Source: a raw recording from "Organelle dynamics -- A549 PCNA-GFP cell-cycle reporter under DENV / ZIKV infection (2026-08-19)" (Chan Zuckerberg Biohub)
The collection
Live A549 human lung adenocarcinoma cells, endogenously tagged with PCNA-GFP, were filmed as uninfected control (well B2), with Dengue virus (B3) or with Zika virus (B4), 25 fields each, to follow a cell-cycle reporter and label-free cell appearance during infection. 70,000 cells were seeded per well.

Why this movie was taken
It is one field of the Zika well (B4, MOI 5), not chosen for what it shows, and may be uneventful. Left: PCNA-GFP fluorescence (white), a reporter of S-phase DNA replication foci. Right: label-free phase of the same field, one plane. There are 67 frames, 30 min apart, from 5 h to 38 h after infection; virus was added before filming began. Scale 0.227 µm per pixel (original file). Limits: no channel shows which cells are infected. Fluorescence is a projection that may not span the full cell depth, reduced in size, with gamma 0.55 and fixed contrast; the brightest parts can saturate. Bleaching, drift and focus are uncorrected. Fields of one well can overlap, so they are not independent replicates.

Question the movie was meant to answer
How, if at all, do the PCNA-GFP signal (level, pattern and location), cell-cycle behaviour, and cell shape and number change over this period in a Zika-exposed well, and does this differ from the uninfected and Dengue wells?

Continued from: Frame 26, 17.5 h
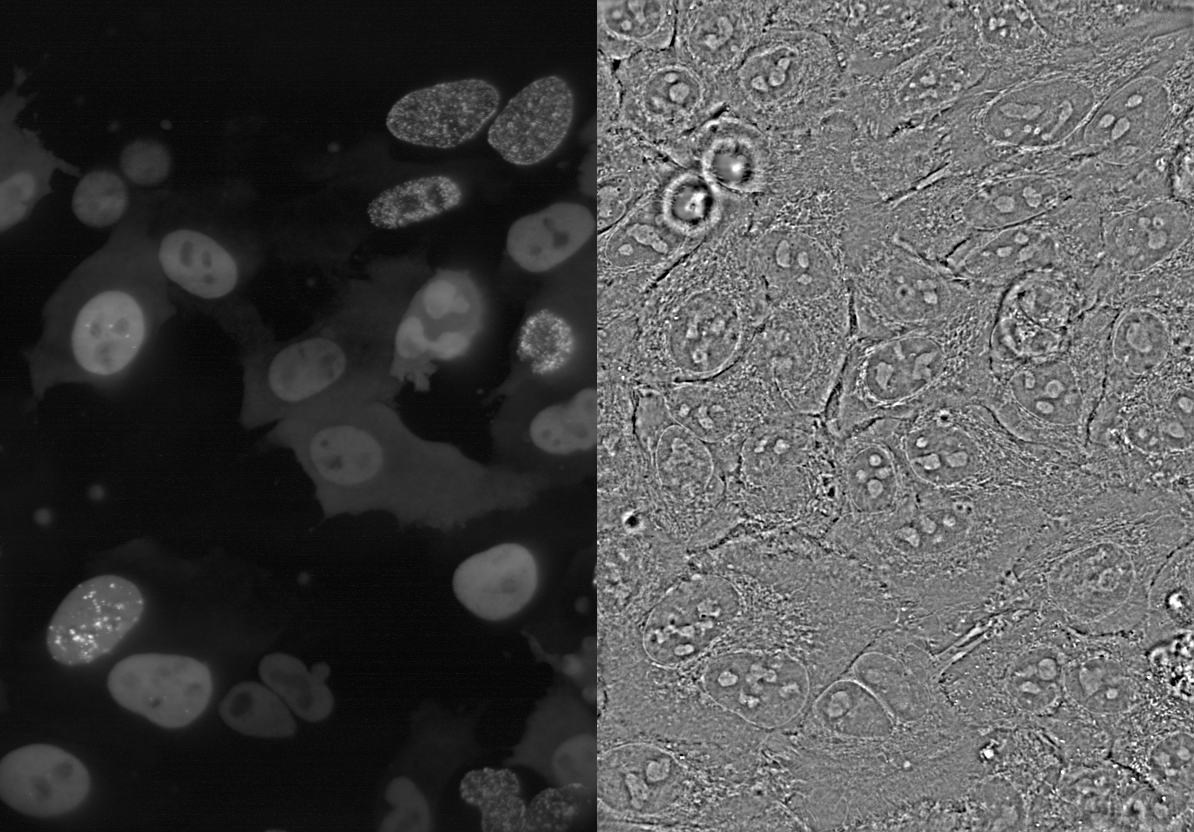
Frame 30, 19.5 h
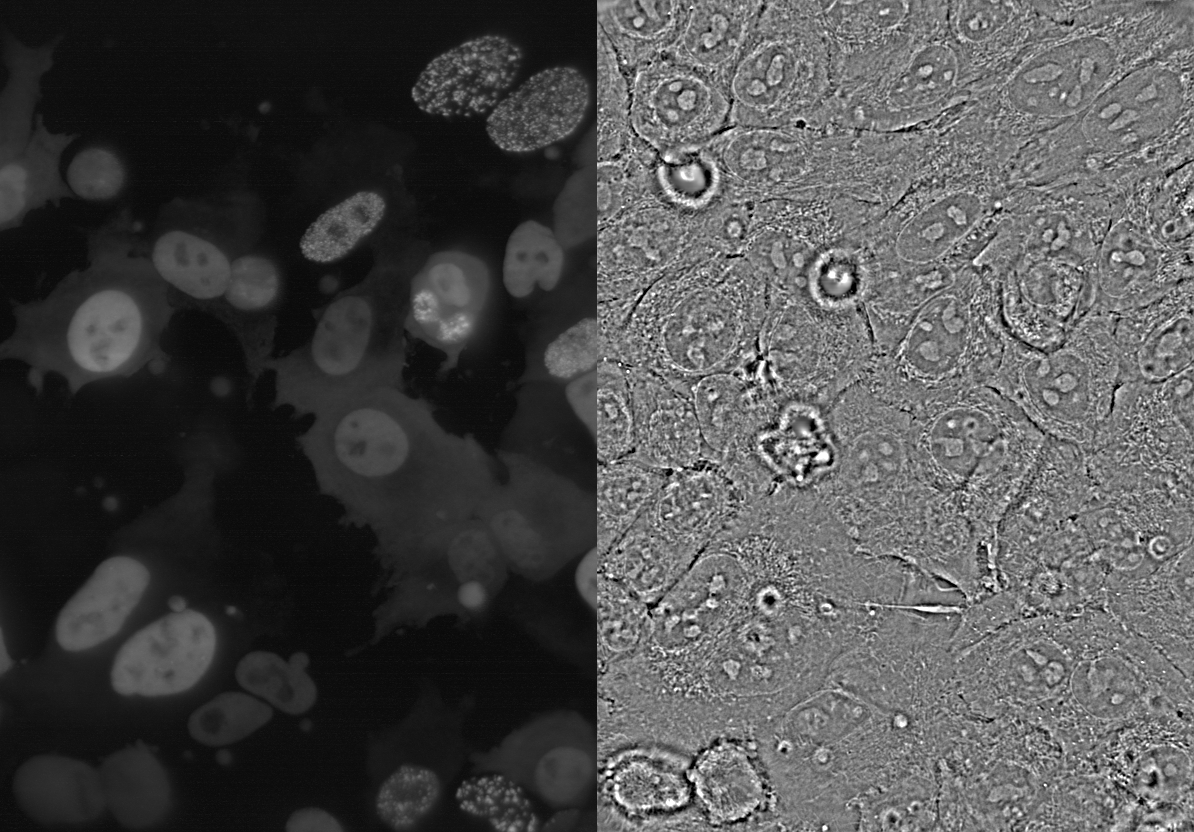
Two more tagged cells go from G2 through mitosis, while the multilobed body begins to replicate DNA. In the cell below and right of the central daughters, PCNA floods the cytoplasm by 18.0 h, after nuclear envelope breakdown. Two blebbing daughters appear at 18.5 h, and faint nuclei are re-forming by 19.5 h. The lowest-left cell follows, with two rounded daughters at 19.5 h, about 3.5 hours after its S phase ended. The lagging nucleus of the adjoining pair turns smooth by 18.5 h, entering G2.

In the multilobed body, two PCNA-rich compartments abruptly gain bright foci at 19.5 h while the third stays smooth. A single nucleus would be expected to start everywhere at once, so the smooth compartment is probably a separate nucleus, in the same cell or in an overlapping one; repair foci are possible. The replicating part has reached S phase about 9.5 hours after mitosis.

An untagged cell left of centre blebs violently at 18.0 h and shrinks to a compact remnant, consistent with apoptosis; whether it was infected is unknown. The central daughters still lack foci.

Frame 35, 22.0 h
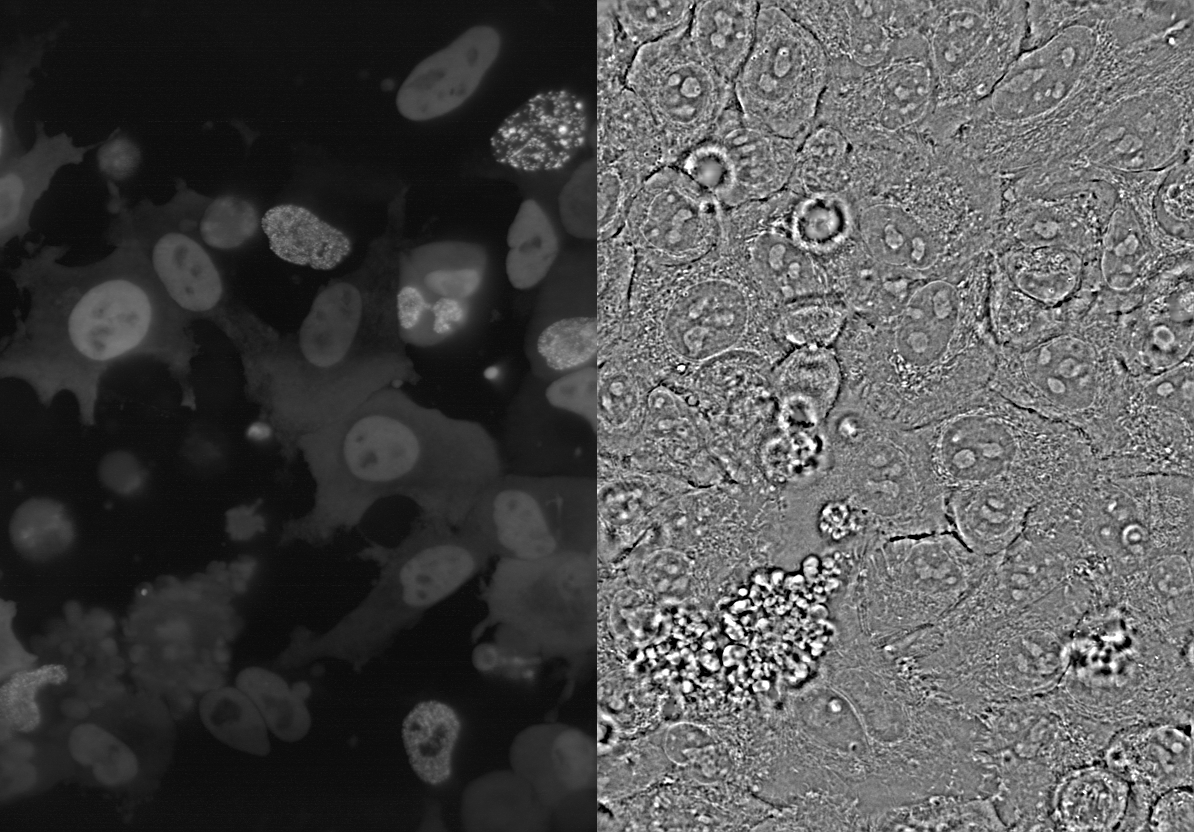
The adjoining lower-left pair was one binucleate cell, and its mitosis goes wrong. At 20.0 h both G2 nuclei release PCNA together into a single undivided cell body, so shared cytoplasm brought them into mitosis at once although one had finished S later. At 20.5 h the body blebs and splits unevenly, and at 21.0 h thin dark borders part it into apparently three compartments, as in a multipolar division. These flatten by 21.5 h with only shadowy nuclei that PCNA has not refilled, then break into separate masses of blebs at 22.0 h, probably apoptosis. Newly tetraploid cells in other systems often divide multipolarly because of surplus centrosomes (PMC11287020); neither centrosomes nor virus is visible here.

A second death begins at 20.5 h beside the newly divided cells below right of the centre, where a tagged cell breaks into bright beads. Elsewhere the cycle completes. The lowest-left daughters flatten and rebuild nuclei by 20.5 h, and an untagged cell left of centre, with a chromosome plate at 21.0 h, appears as two daughters at 22.0 h. The left nucleus of the upper-right pair finishes S by 21.0 h, about 14 hours after its foci appeared, while its neighbour moves into coarse late-S foci.

In the multilobed body, a thin PCNA-containing bridge joins the two replicating compartments, so they are lobes of one nucleus; the third stays smooth.

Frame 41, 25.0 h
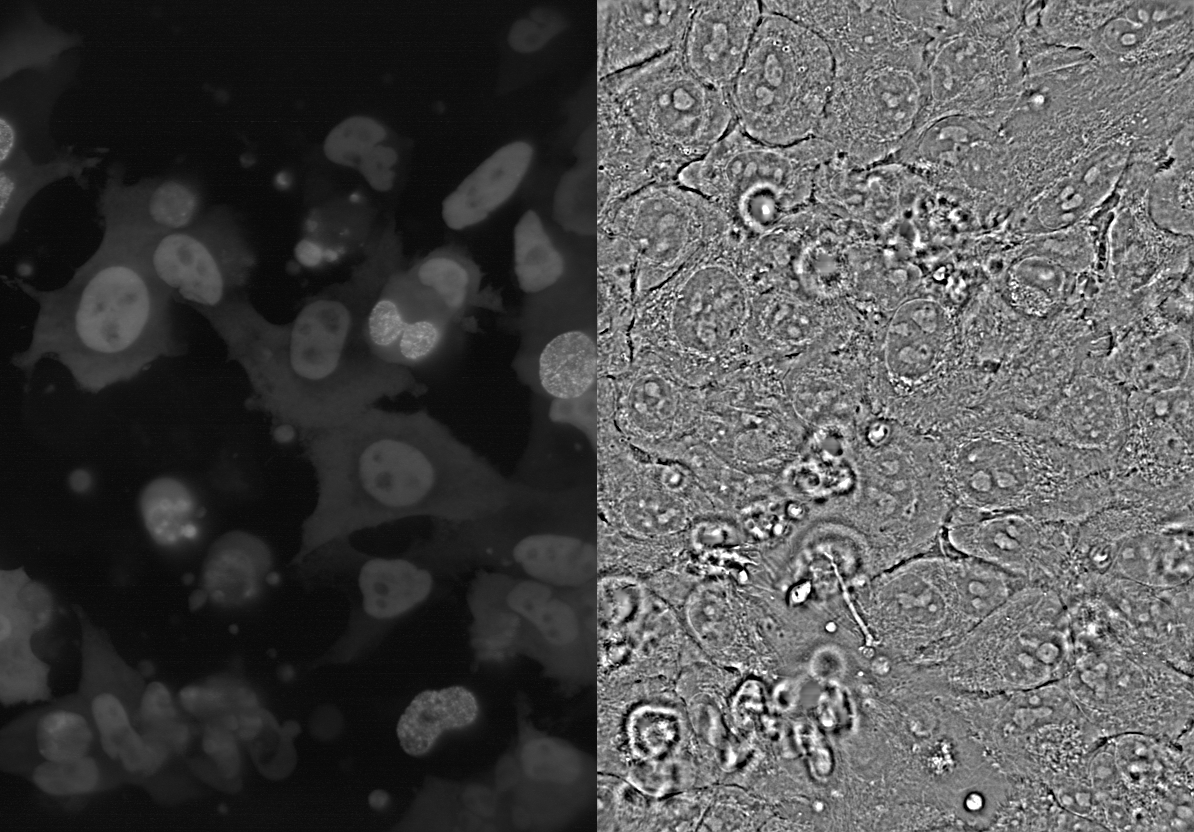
An S-phase cell dies here while replication and division continue around it. The fine-focus nucleus above the central cells still holds its PCNA pattern at 23.0 h, shrinks and rounds by 23.5 h, and is broken into several pieces at 24.0 h as its cell blebs. Nuclear shrinkage followed by fragmentation is strong evidence of apoptosis, about six and a half hours into S phase and some 18 hours after this cell left mitosis. Replication stress or Zika could be the trigger, but infection is not visible.

The upper-right G2 cell releases PCNA throughout a rounded body at 23.0 h, about two hours after finishing S, and has divided by 23.5 h; the daughter now above the dying cell rebuilds a lobed nucleus, perhaps from imperfect chromosome segregation. Its former neighbour loses its late-S foci by 23.5 h and enters G2 after an S phase of about 14.5 hours.

The binucleate cell's remains swell into smooth lobes, consistent with late membrane failure and supporting death after an abnormal mitosis. In the multilobed body, two lobes still replicate, now with fine foci, while the third stays smooth. The left nucleus, smooth since 11.5 h, still has not entered mitosis.

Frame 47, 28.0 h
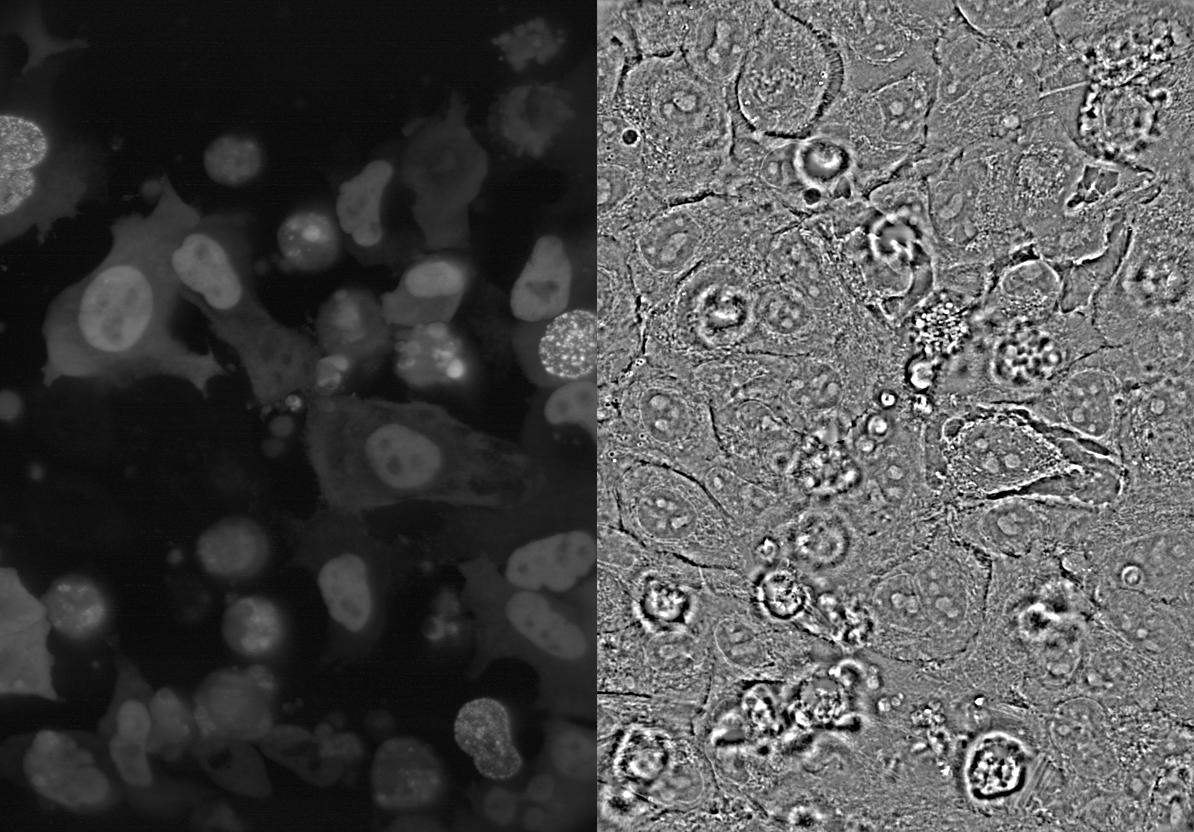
Death now reaches several tagged cells in different phases of the cycle. In the multilobed body, the two joined lobes hold S-phase foci until 27.0 h, then fragment into bright clumps as their cell blebs at 27.5 h. The smooth third nucleus survives, in its own intact cytoplasm by 28.0 h, so it most likely belongs to an overlapping cell, possibly the sister from the 10.0 h division; only the bilobed nucleus was replicating, and it died in S phase.

The upper central daughter also dies: its foci-free nucleus shrinks at 27.5 h and is fragmented in a granular, blebbing cell at 28.0 h, about 17 hours after division. Its sister keeps a smooth nucleus but is retracting. A third loss is one daughter of the 23 h division, at the top of the field, whose smooth lobed nucleus breaks up at 28.0 h, about 4.5 hours after birth. Apoptosis is thus not confined to S phase or mitosis.

The upper-right G2 cell releases PCNA by 26.0 h, about 2.5 hours after S phase, and splits by 26.5 h into bodies that bleb hard. By 28.0 h one probable daughter spreads with a faint nucleus while another body still blebs. The right-edge nucleus gains coarser foci, so replication continues. Zika remains a possible, unproven cause of the deaths.

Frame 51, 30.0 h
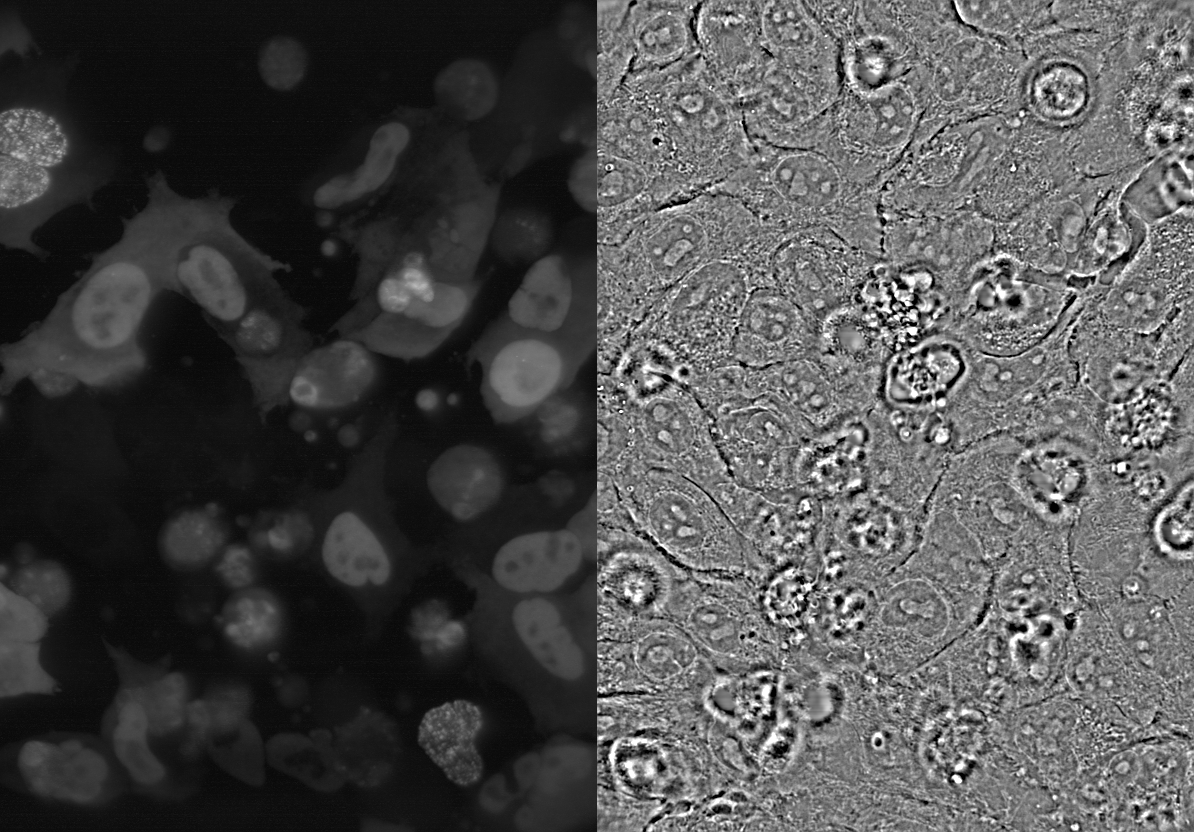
The remaining central daughter now dies within an hour or so of its sister. It retracts sharply by 28.5 h, leaving retraction fibres, and by 29.0 h its smooth nucleus is replaced by a PCNA streak in a rounded body that becomes smooth. Neither sister showed S-phase foci in about 17 hours, so both probably died in a long G1. Similar inherited protein levels, shared infection or local damage would each fit their timing.

Two other cells are lost. A smooth-nucleus cell at the right edge breaks into blebs by 29.5 h, and of the blebbing bodies left by the two recent upper-right divisions, one ends as a smooth sphere. The probable daughter of the 26 h division spreads, but PCNA does not gather clearly in a nucleus.

The cycle continues among survivors: the right-edge nucleus loses its coarse late-S foci between 29.0 and 30.0 h, entering G2 after about 12.5 hours of replication, while the upper-left pair and a lower-right nucleus still replicate. The left nucleus has now stayed smooth for over 18 hours without dividing; PCNA is about twice as concentrated there as in its cytoplasm, against more than fivefold at 12 h. Bright fragments over the surviving smooth nucleus near the dead bilobed cell are probably debris.

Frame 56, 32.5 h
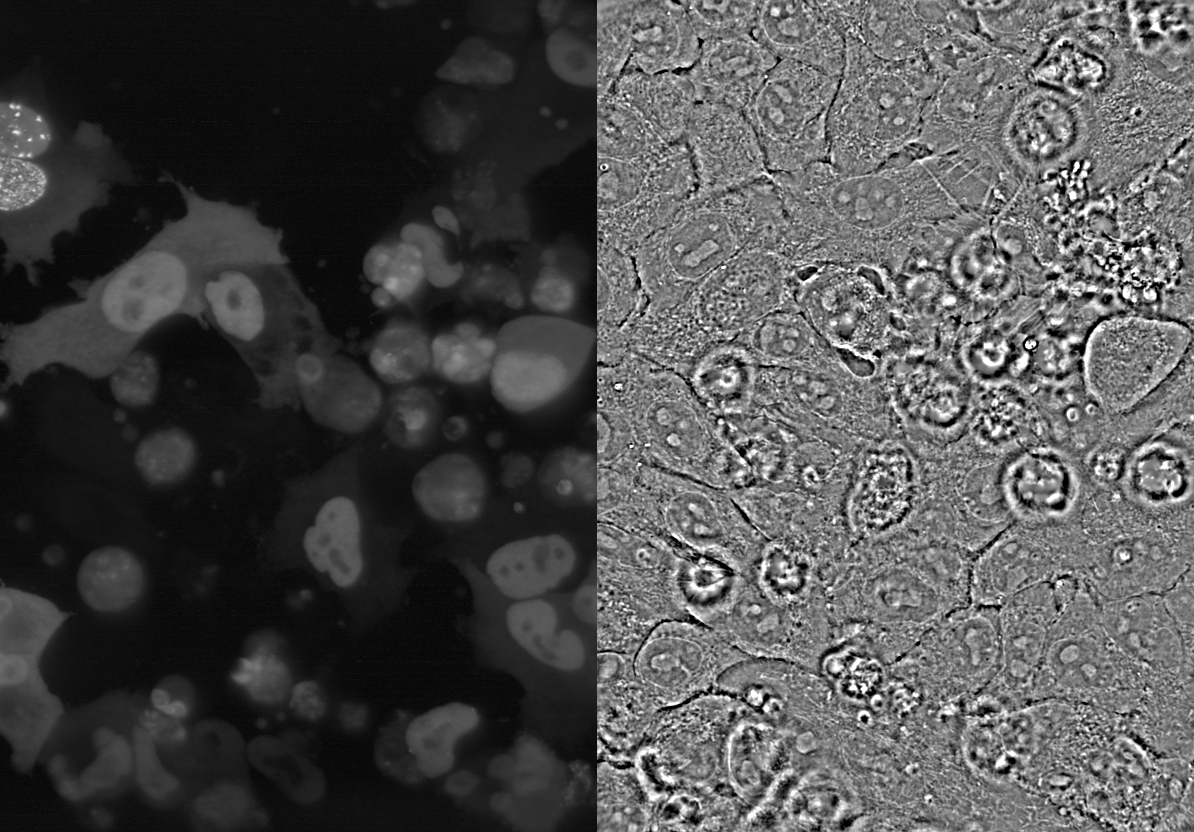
Death continues to spread among tagged cells while survivors still complete replication. The smooth-nucleus cell beside the dead bilobed cell retracts at 30.5 h and breaks into blebs by 31.0 h, so it outlived its neighbour by only about 3 hours. Above it, the dim, spread cell that probably came from the 26 h division also blebs apart from 31.0 h, within about 5 hours of birth and without a clear PCNA-filled nucleus. The smooth-nucleus neighbour of the right-edge G2 cell goes abruptly between 32.0 and 32.5 h, leaving a compact PCNA mass. This clustering could reflect local infection or stress, but neither is labelled.

The right-edge G2 cell itself contracts by 32.5 h, with more PCNA outside a blurred nucleus. It may be starting mitosis, about 2.5 hours after S phase, or failing like its neighbours.

The lower-right nucleus passes from coarse late-S foci at 32.0 h to nearly smooth at 32.5 h, entering G2. In the upper-left pair, one nucleus reaches sparse, large late-S foci while the other keeps dense, fine ones. They are out of step, but that alone does not prove separate cells.

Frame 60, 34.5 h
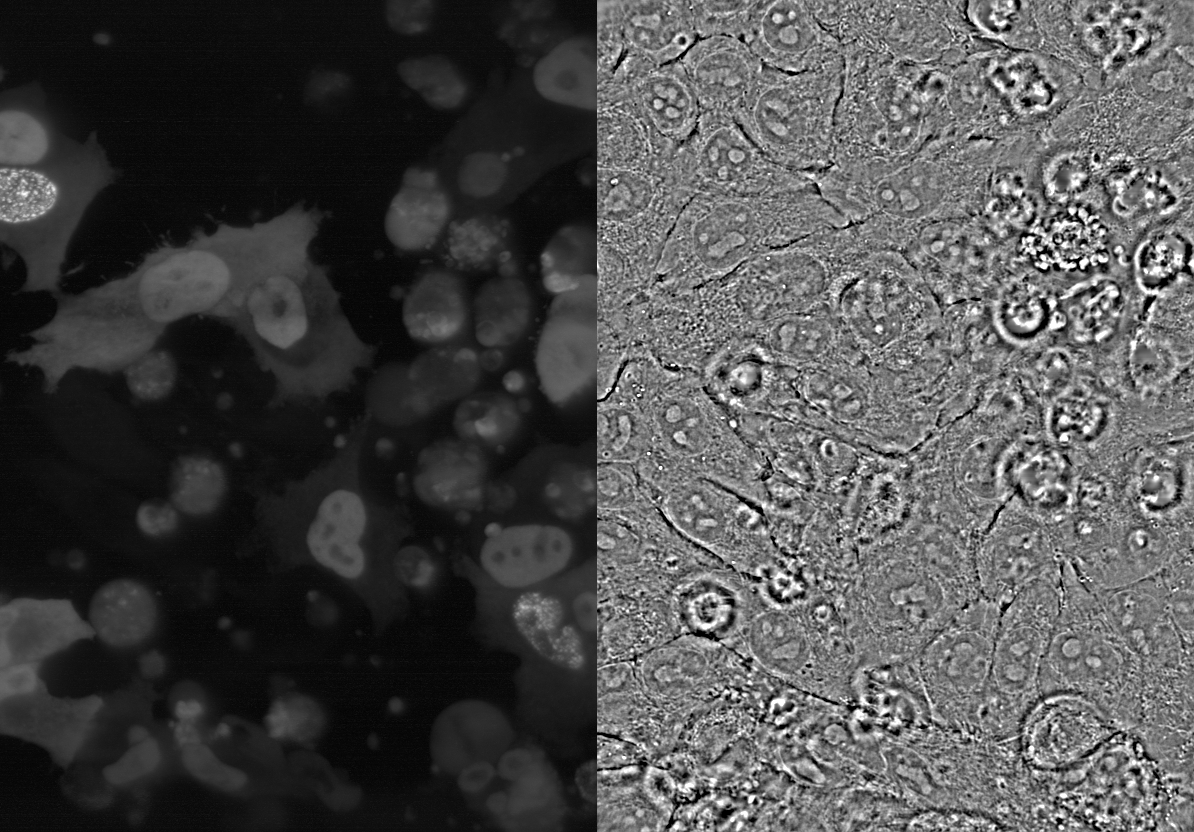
Two survivors reach mitosis and another enters S phase, while death continues around them. The contracted right-edge G2 cell was preparing to divide: by 33.0 h PCNA fills a smooth sphere evenly, as expected after nuclear envelope breakdown, about 3 hours after its S phase. A band that excludes PCNA at 33.5 h is probably its chromosome plate; at 34.0 h a border crosses the changed body, suggesting two daughters partly out of view. The lower-right G2 nucleus probably follows, its PCNA diffuse in a rounded cell at 34.5 h, only about 2 hours after its late foci vanished.

The lower nucleus of the right-hand pair gains many foci between 34.0 and 34.5 h, entering S phase presumably from G1; its neighbour stays smooth. At the upper left, one nucleus loses its late-S foci by 33.0 h and enters G2 while the other keeps replicating.

Beside the dead bilobed cell, a squeezed, smooth PCNA-filled nucleus compacts as its cell blebs at 33.5 h, and only scattered vesicle-like fragments remain at 34.0 h, consistent with apoptosis. It was the lobed daughter of the 23 h division, dying about 10 hours after birth. Zika's role remains unproven.

